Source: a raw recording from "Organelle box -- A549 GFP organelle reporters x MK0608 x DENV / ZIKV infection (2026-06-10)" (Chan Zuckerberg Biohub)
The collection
Live A549 human lung adenocarcinoma cells, each well with one GFP organelle marker and one mCherry virus reporter, are filmed uninfected or infected with dengue or Zika virus, with MK-0608 (an inhibitor of viral genome replication) or its solvent DMSO.

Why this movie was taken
It is one of 16 fields of Zika virus with 30 uM MK-0608 (well D5); fields may overlap and are not independent replicates. Comparison movies cover Zika with DMSO and uninfected cells with either. Top left: GFP-TOMM20 (mitochondrial outer membrane), maximum projection that may not span the full cell depth. Top right: label-free phase, one plane. Bottom left: mCherry pAL17, a ZIKV translocation sensor; from general knowledge, such sensors sit in the endoplasmic reticulum and move to the nucleus once cut by the viral protease. Bottom right: merge, GFP green, mCherry magenta. Four frames, at 0, 6, 12 and 18 h after the first; filming began a few hours after virus addition, dose not given. 0.352 µm per pixel; gamma 0.7, bright parts can saturate; no bleaching, drift or focus correction. Events between frames are unseen.

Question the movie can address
With virus and MK-0608 present, do mitochondrial layout, sensor location and cell appearance change over 18 h, and how?

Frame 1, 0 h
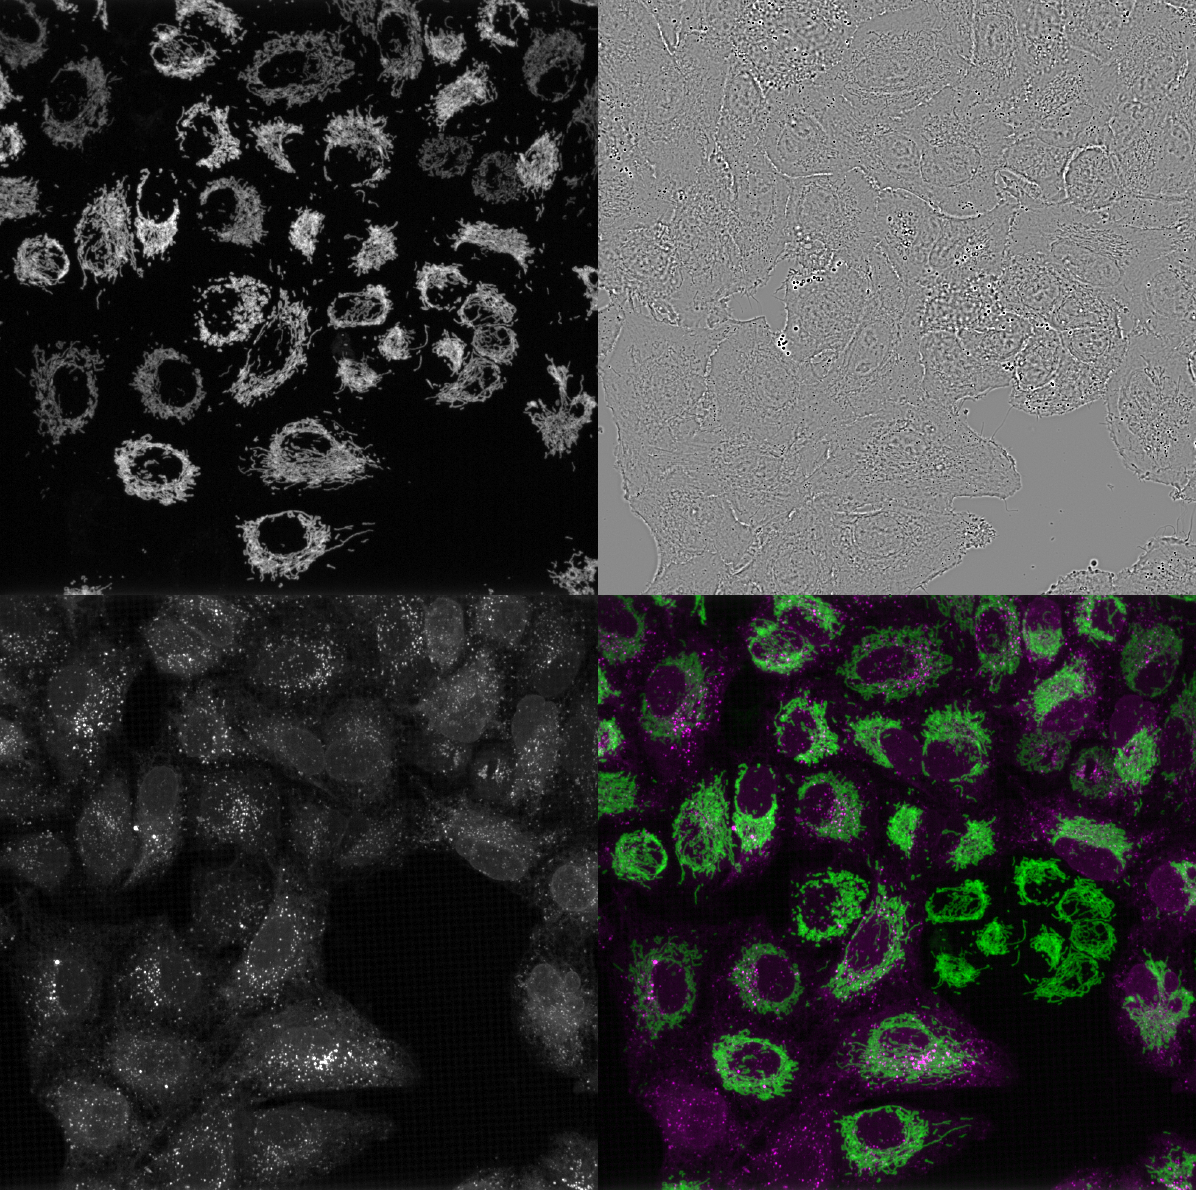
These A549 cells carry two reporters that follow the host and the virus separately. GFP-TOMM20 marks the mitochondrial outer membrane, whose network is shaped by fusion, fission and transport along microtubules. The pAL17 sensor should report Zika NS2B-NS3 protease: cleavage frees mCherry from the ER to enter the nucleus. MK-0608, a nucleoside analogue, is known to stall the viral polymerase, so entry and translation of incoming RNA may proceed while amplification should not. The experiment asks whether cells then keep their normal organization.

At this point, a few hours after virus addition, most cells look healthy: they are spread and in contact, with open gaps in the sheet. Their mitochondria form mainly tubular networks around or to one side of the nucleus, with some filaments reaching outward; one central cell has shorter, more separate pieces, so fragmentation already exists in a minority.

Most of the sensor still looks ER-bound: its signal is lacy toward thin cell margins and draws a fine rim around many nuclei, as an ER protein does in the nuclear envelope. It also fills many perinuclear puncta, probably mCherry accumulating in lysosomes, which it resists. Several nuclei are already as bright as their cytoplasm or slightly brighter, and uninfected cells show this too, so modest nuclear signal cannot be read as cleavage. Expression is mosaic: a compact, granule-rich cluster has bright TOMM20 but almost no sensor, so it cannot report protease activity, and some sensor-positive cells lack TOMM20.

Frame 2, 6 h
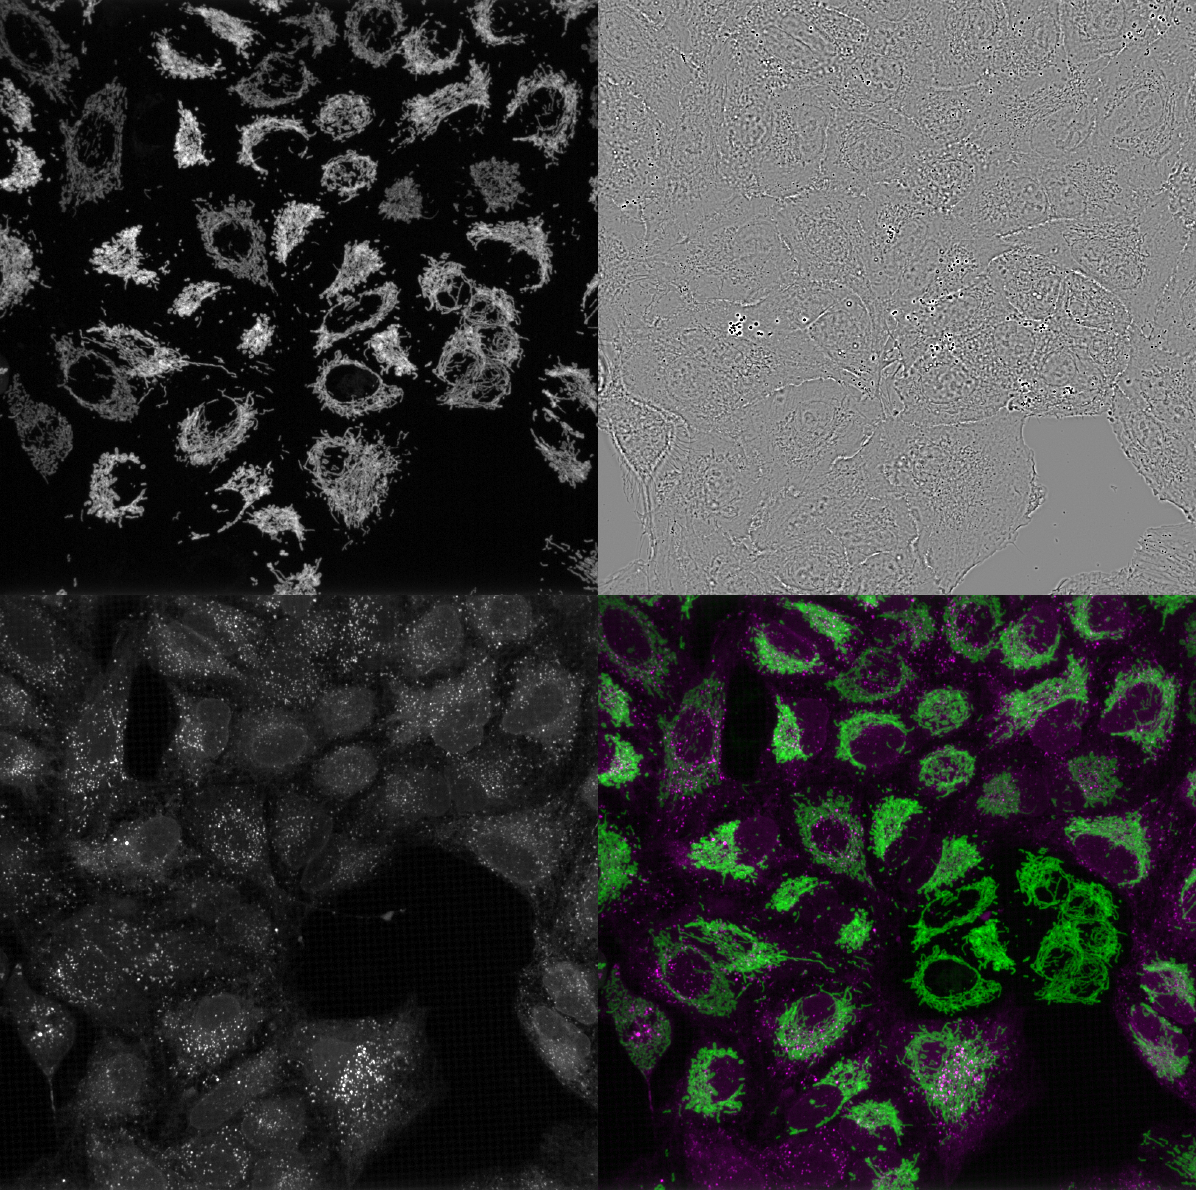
The cells keep migrating and spreading, and their organelles show no population-wide disruption. They have closed a small gap in the sheet and narrowed the large one; beside another opening, a slender cell trails a thin process. The sensor-negative cluster has flattened into broader cells with less conspicuous granules, so its earlier compactness probably reflected incomplete spreading rather than injury.

Mitochondria remain mostly tubular and perinuclear, and cells at the cluster's edge even show long, well-resolved filaments. A few cells elsewhere have short, thick pieces, but such cells existed at the start, and with this much movement I cannot tell whether they are the same ones.

The pAL17 signal still combines diffuse cytoplasm, perinuclear puncta and modestly bright nuclei, with no clear new nuclear accumulation. This fits too little protease to shift the sensor, as expected if MK-0608 blocks amplification, but uninfected cells, or infection too early to detect, would look the same.

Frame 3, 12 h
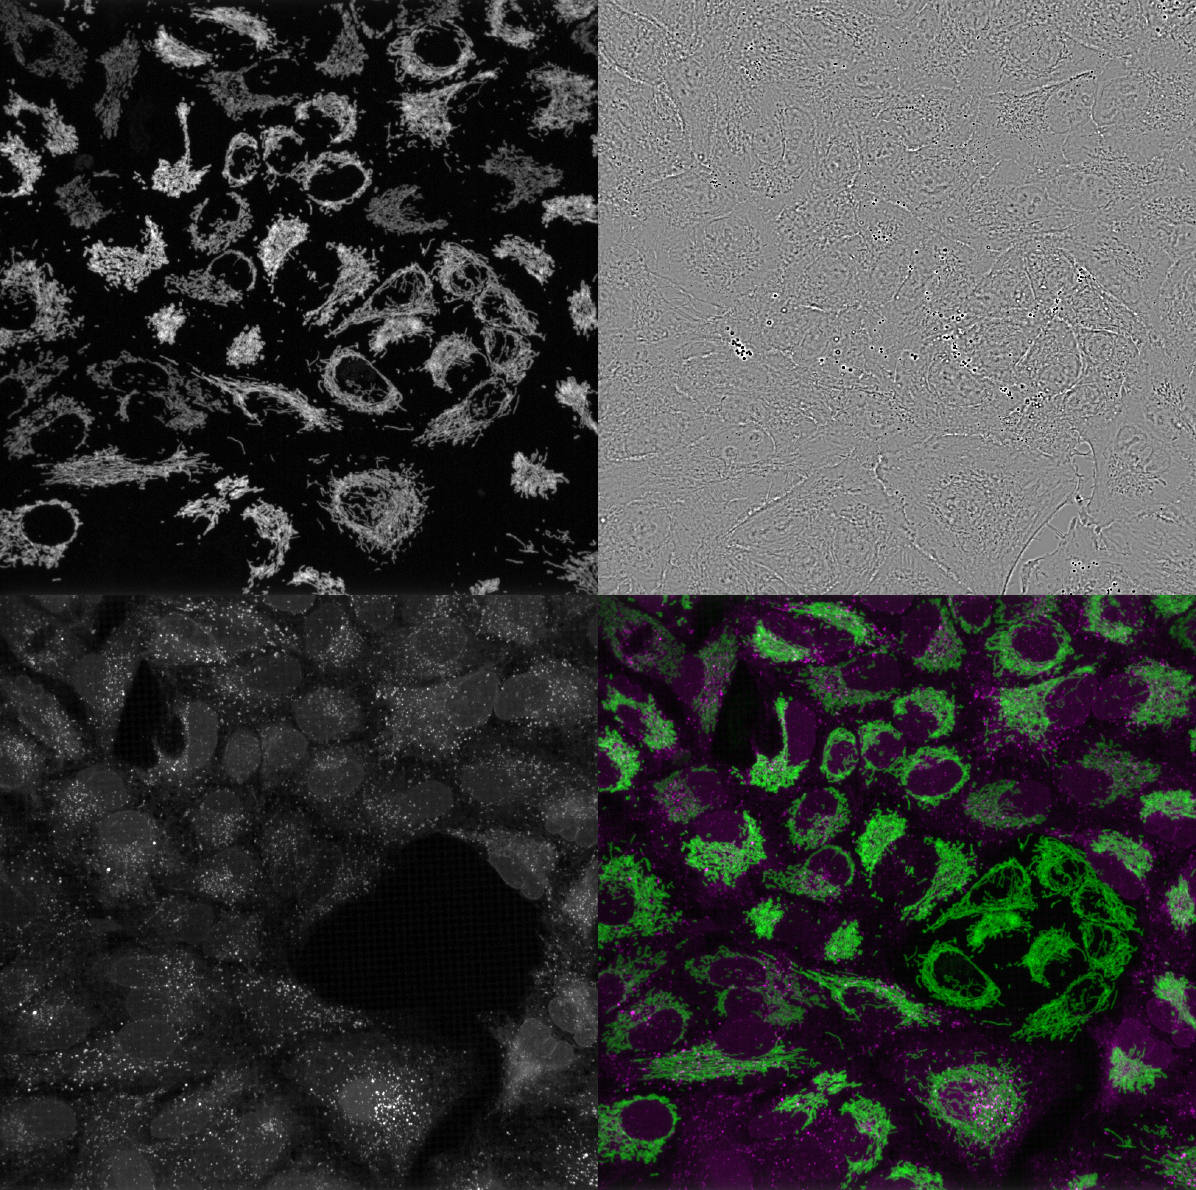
The cells have nearly completed the sheet, so migration and spreading continue normally with virus and drug present. Cells have moved into most of the large opening, and the one beside the slender cell has closed. Sensor-positive cells now border the sensor-negative group, whose members have moved apart and flattened further, supporting the incomplete-spreading explanation for their early compactness.

Mitochondria follow these shape changes: stretched cells align long filaments along their axis, probably on microtubules, while others keep rings or one-sided perinuclear networks. Some networks consist of shorter pieces, but they remain a minority and do not amount to spreading fragmentation.

The sensor has begun to move in at least one cell. In the large puncta-rich cell the nucleus is about 40% brighter than at 6 h while its cytoplasm is unchanged, taking nucleus over cytoplasm from about 1.7 to 2.4; this fits early release of mCherry by the protease. Elsewhere nuclei are only modestly bright, many still rimmed, with no general translocation. In a DMSO-treated Zika field at this hour many nuclei are already bright discs, whereas uninfected fields show almost none. MK-0608 is therefore probably holding protease accumulation back, provided both wells received the same dose.

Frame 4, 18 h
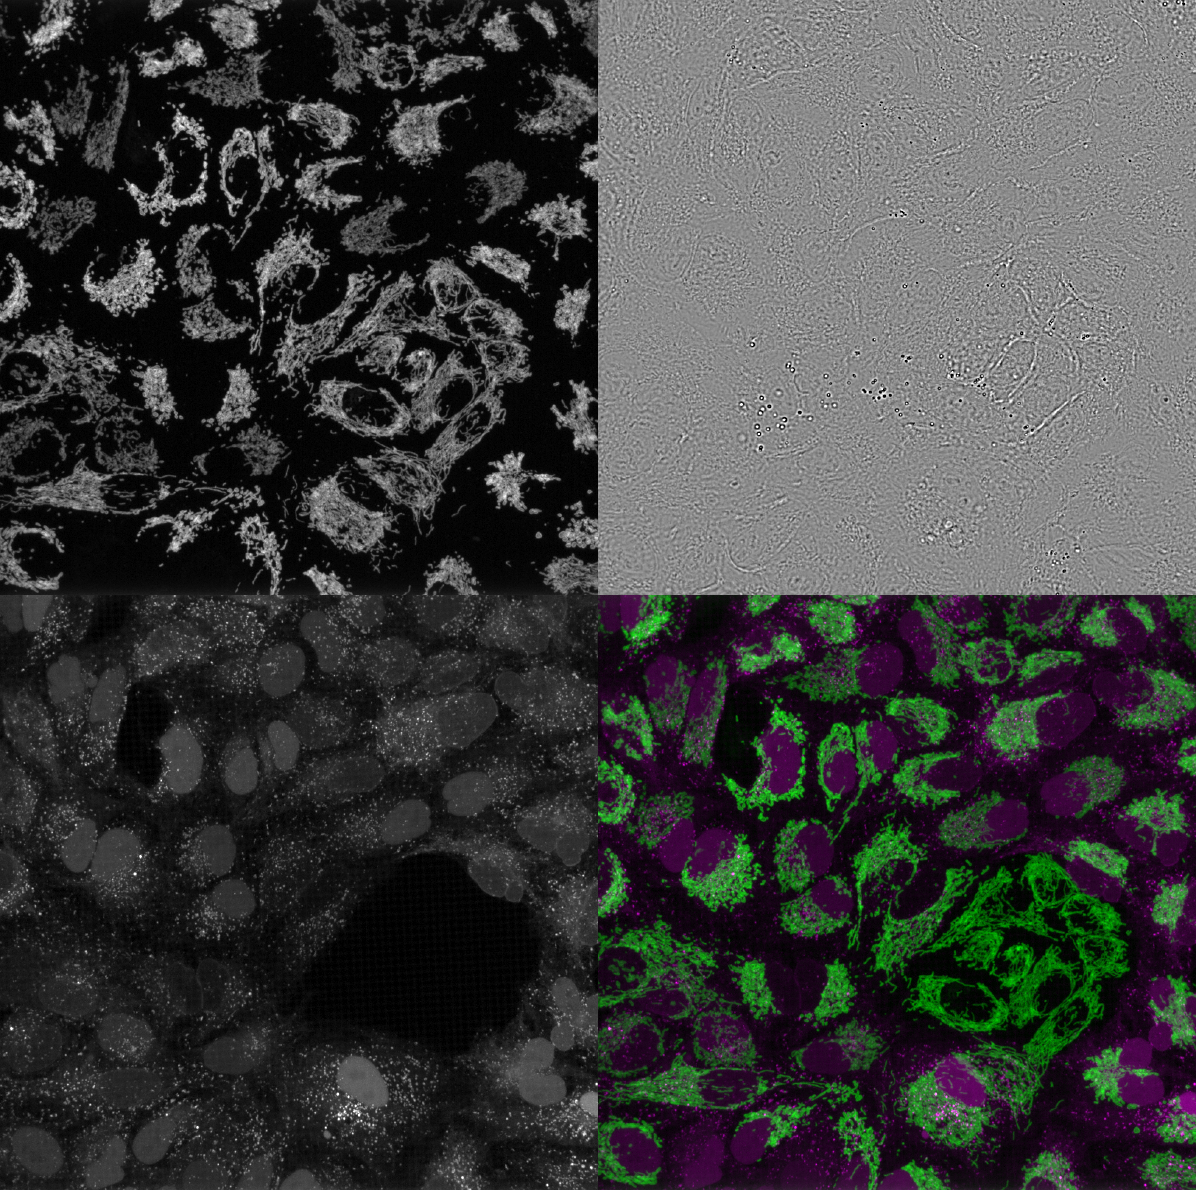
The sensor has moved from ER to nucleus in many cells: nuclei are now smooth discs clearly brighter than the surrounding cytoplasm, about 15 strongly so against 2 at 12 h. In the large puncta-rich cell nucleus over cytoplasm rises from about 2.4 to 3.9, and the signal spares nucleoli, so it lies in the nucleoplasm. NS2B-NS3 cleavage is the likely cause. Uninfected fields, with or without MK-0608, also spread and close gaps but show no such shift, so flattening or drug alone does not explain it; in the DMSO-treated Zika field it is widespread by 12 h. MK-0608 thus seems to delay protease accumulation without preventing it, probably through incomplete inhibition; slow translation of incoming RNA could contribute.

Mitochondria are short, beaded or ring-like in many sensor-positive cells, including the one beside the narrow sensor-dark strip, while others stay filamentous. The overall loss of filament alignment since 0 h is small and no larger than in some uninfected fields, where similar pieces appear, so culture time or light stress may suffice and a viral effect is not shown. The sensor-negative group keeps long filaments, but it was more filamentous from the start. The last gap has closed and the sheet stays spread, without the rounded cells seen by now in the DMSO-treated Zika field, so I see no overt cell death.

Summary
These A549 cells report host organization through TOMM20 and, in principle, Zika protease activity through pAL17. MK-0608, shown to inhibit Zika replication in other cells (PMC4862633), should block amplification of viral RNA but not translation of RNA that has already entered. At 0 h most cells have tubular perinuclear mitochondria, and the sensor shows a lacy ER pattern with nuclear rims, many puncta and some modestly bright nuclei. By 6 h cells are spreading into the gaps, and by 12 h the sheet is nearly closed. The sensor-negative group flattens, and stretched cells align their mitochondria along their length, so motility and organelle transport continue. At 12 h the sensor has begun to enter the nucleus in at least one cell, without a general shift.

By 18 h nuclei strongly outshine the surrounding cytoplasm in many sensor-positive cells, as expected after protease cleavage; a similar ER-anchored reporter moves to the nucleus in dengue infection (PMC9640912). A DMSO-treated Zika field shows this about 6 h earlier and in more cells, and uninfected fields do not show it. MK-0608 therefore seems to delay the viral signal without abolishing it. Some cells carry short, beaded or ring-like mitochondria, but uninfected cells do too. The sheet remains spread, with no obvious wave of death.

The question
Yes for the sensor and the sheet, not clearly for mitochondria. Strongly nuclear sensor is seen in about 4, 4, 2 and 15 cells at 0, 6, 12 and 18 h; in the DMSO-treated Zika field the counts are about 10, 13, 27 and 30, and uninfected fields end with 1 to 6. A second field of this well behaves alike, though it is not independent. Mitochondria lose filament alignment only slightly, no more than in some uninfected fields, so virus and drug need not be the cause; the most beaded networks are in the DMSO-treated Zika field. Cell appearance changes mainly through spreading and gap closure, mostly between 0 and 12 h, without overt damage. Open questions are whether late protease comes from incomplete inhibition or from incoming RNA, and whether the wells received the same virus dose; one DMSO infected field is thin evidence.

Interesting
1. The sensor-negative cells stay together for 18 h and keep filamentous mitochondria. They may be a clone that lost or silenced the sensor. Grouping is clear, clonality likely; their networks were more filamentous from the start, so this is not evidence that they escape infection. Viral envelope or dsRNA staining afterwards would compare infection inside and outside the group.

2. The large puncta-rich cell, probably the same one throughout, has a nucleus-to-cytoplasm ratio of about 1.3, 1.7, 2.4 and 3.9 at the four times, with nucleoli left dark at 18 h. High sensor expression may explain its brightness, but a rising ratio in one cell means redistribution, probably by cleavage. A cleavage-resistant sensor would test it. A lysosome dye would identify the puncta.

3. Many cells hold mitochondria in a cap on one side of the nucleus, including several with bright nuclei at 18 h. Polarized microtubules probably explain this, since caps exist at 0 h and in uninfected fields. Zika replication vesicles are known to cluster on one side of the nucleus in A549 cells (PMC13288479), but displacement of mitochondria by them is speculative here. Measuring cap asymmetry across conditions, with ER and NS3 staining, would discriminate.

